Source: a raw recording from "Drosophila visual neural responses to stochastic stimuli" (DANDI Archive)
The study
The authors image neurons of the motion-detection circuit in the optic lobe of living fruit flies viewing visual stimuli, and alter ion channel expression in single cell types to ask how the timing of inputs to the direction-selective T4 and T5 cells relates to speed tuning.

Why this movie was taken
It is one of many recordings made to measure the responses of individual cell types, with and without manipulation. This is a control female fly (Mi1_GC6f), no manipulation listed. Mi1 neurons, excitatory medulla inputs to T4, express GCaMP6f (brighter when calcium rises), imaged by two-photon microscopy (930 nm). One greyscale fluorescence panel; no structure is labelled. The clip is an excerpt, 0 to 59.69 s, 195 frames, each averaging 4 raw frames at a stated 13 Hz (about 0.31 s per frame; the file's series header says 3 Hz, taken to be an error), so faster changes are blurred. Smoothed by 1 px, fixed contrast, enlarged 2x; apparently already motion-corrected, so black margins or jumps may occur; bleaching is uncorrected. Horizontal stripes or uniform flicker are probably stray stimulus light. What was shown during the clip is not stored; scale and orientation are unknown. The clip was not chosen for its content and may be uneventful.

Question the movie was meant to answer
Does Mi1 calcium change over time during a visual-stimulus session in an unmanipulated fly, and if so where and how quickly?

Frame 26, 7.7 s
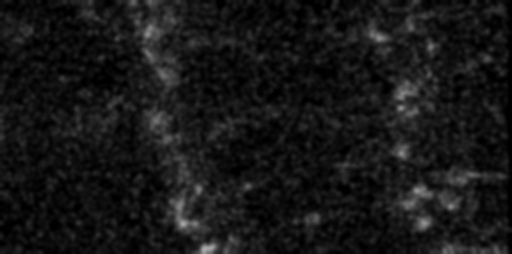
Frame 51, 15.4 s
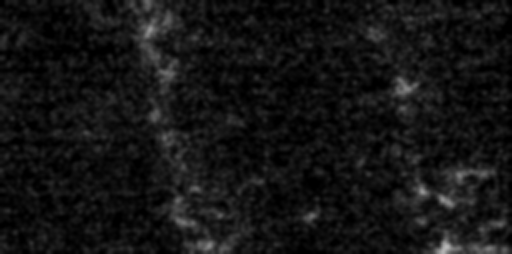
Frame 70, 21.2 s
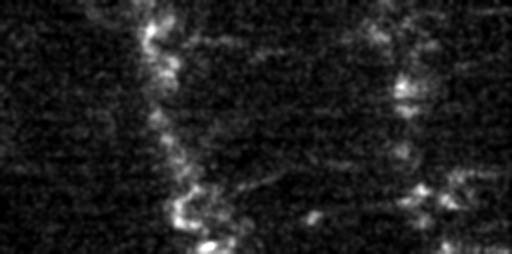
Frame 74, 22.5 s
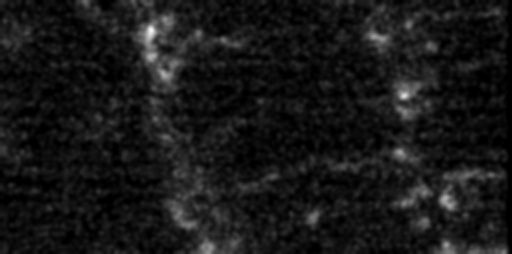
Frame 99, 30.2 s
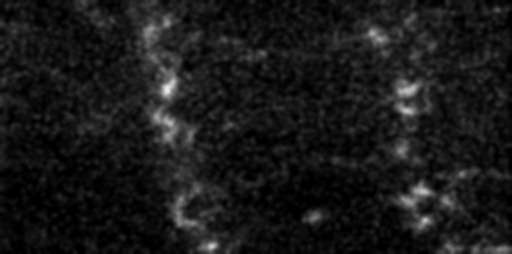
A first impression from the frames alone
Stray-light stripes come in bouts near each broad Mi1 response and may be a built-in stimulus record. Seen in the frames: fine horizontal stripes in the dark tissue look clearest at about 1.5-3.4, 11.7-13.5, 22.2-23.7, 32.9-35.7, 44.3 and 52.6-54.5 s. They are weak or absent at about 7.7-10.2, 16.9-20.3, 27.1-30.5, 45.8-51.1 and 59.7 s. These bouts overlap or follow the broad strand rises near 1.2, 11.7, 21.2, 31.1, 40.9 and 51.1 s. From the background: such stripes are probably stimulus light. Inference: the fly may have seen a stimulus lasting a few seconds in each roughly 10 s cycle, which would tie the Mi1 rhythm to vision without the missing stimulus file. My notes used stripes only to rule out artefact. Mean dark-tissue brightness did not repeat, but stripe contrast is a different quantity and was not measured. Stripe onset relative to calcium onset is unclear: at 31.4 s the strand is bright with few stripes.

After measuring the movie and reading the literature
Stray projector light records the fly's hidden stimulus
In three of six fly brain movies, faint stripes in dark tissue switch on for 5 s in every 10 s; they most likely mark steady grey rests between bouts of flickering light, so these movies carry a rough record of what the fly saw.

Mi1 is an ON-type medulla neuron feeding T4, and the file does not say what this fly saw; the stimulus file and source Methods could not be read, so screen content below is inference. The first reader noticed fine stripes in dark tissue and guessed that they record the stimulus. The pixels support a record but reverse which half is the stimulus.

Stripe power shared by separate arbor-free columns is on for 5 s and off for 5 s in all 6 cycles. A 10.0 s square wave fits with r about 0.83, above all 2000 shuffles. The stripes repeat at about 179 Hz. The nearest paper opened, from the same laboratory, describes projectors updating at 180 Hz and uniform interleaves of typically 5 s. It also says filters kept stimulus light out of the images; the leak here is small but measurable.

The stripe-free halves are not dark. They hold slow full-width bands about ten times stronger than in stripe bouts, changing over about 30 ms of scan time, at nearly equal mean light. Both signatures occur in 3 of 6 movies, one control and two channel-manipulated flies; the other three movies, two of them controls, lack the gate. In 3 of 3 striped movies, background in the flickering half predicts arbor fluorescence one frame later, also after arbor haze is removed. The economical reading is steady grey during stripes and flicker between them.

The calcium link to stripe onset is weaker. In this fly Mi1 rises (P = 0.03) but unevenly, from 2 to 55 counts; in the two other striped flies there is no reliable rise in one and a fall in the other. What the three share is dependence on the preceding flicker: over 17 onsets, calcium after onset was higher when the preceding second was darker (rho = -0.72, permutation P = 0.003). This held after haze removal (-0.77), given prior calcium (-0.76) and without any one fly (-0.66 to -0.81); it was near zero within flicker and weak in settled grey, and no shifted set of onsets reached it. It remains a post hoc test with few onsets, and a step-size version of the control gave -0.50. An ON cell stepping from dark to grey should behave so; the mechanism was not tested.

Four-frame averaging, motion correction and smoothing alter stripe contrast and blur timing but should not create a 5 s gate with opposite slow bands; raw frames would settle this. So the stripes are an optical artefact with practical use: some recordings may carry their own stimulus schedule. Periodicity met the reader's test; a fixed phase to a calcium rise held in 1 of 3 striped flies. The biology is ordinary.

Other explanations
1. Stripes mark the active stimulus (reader). For: calcium rises at their onset in this fly. Against: light is steady during stripes and fluctuates outside them in 3 of 3; the rise is absent or reversed in 2 of 2 other striped movies. 8%. A moving pattern of constant total light during stripes cannot be fully excluded.
2. Electrical pickup (third mains harmonic is also 180 Hz) or scanner noise. For: frequency matches. Against: 5 s gating and a complementary flicker that predicts calcium. 2%.
3. Stripes follow from calcium haze. Against: stripe power lasts 5 s while calcium decays in about 2 s. <1%.
4. Slow bands are out-of-focus calcium. For: haze contaminates the main movie's background (late-grey r = 0.58). Against: about 30 ms changes; SD contrast between halves survives haze removal and distance from arbors. 4%.
5. A self-generated 10 s Mi1 rhythm. Against: onsets sit on the projector cycle; other striped flies lack the rise. 3%.
6. Processing. Averaging 4 raw frames weakens a 180 Hz stripe and sets its apparent phase; motion correction and smoothing shift or blur rows slightly. Neither is expected to make a 5 s gate with opposite slow bands, but stripe contrast, exact frequency and latency could be altered; raw frames were not available. 1%.

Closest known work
Nearest opened: PMC10522332 (opened), same lab: projectors in monochrome mode at 180 Hz, uniform same-mean interleaves typically 5 s, two-photon at 930 nm and 6-13 Hz. Same: stripe frequency, interleave length, equal mean light. Differs: gratings, and it says filters prevented stimulus light from leaking into images. Left as new: a small leak in 3 of 6 movies here that gives the timing of the protocol.
PMC7515906 (opened): fly medulla two-photon set-up; says stimulus light in the detection range makes an image artefact and filters it. In the passages read, no recovery of stimulus timing from it.
PMC10082110 (search hit only; not opened): DLP projectors for visual electrophysiology.
PMC9474608 (source): not openable.

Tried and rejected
Measurements against or not helping: stripe phase advance was inconsistent (R = 0.01-0.15), so no phase-locked clock was shown. The flicker sequence did not clearly repeat between cycles. Mean background differs little between halves. Onset steps by place: middle strand P = 0.04, top 0.06, bottom 0.15, right band 0.35-0.43. Settled-grey lag-1 correlation in the main movie was as high as in flicker before haze removal (0.53 against 0.56), 0.26 after. In unstriped other5, lag-1 correlation was also 0.46, but t = -2.1 once current values are controlled. Late-grey step control -0.50. Unstriped movies show weak shared bands too (half-correlation 0.20-0.30 against 0.62-0.74), at least partly other causes.

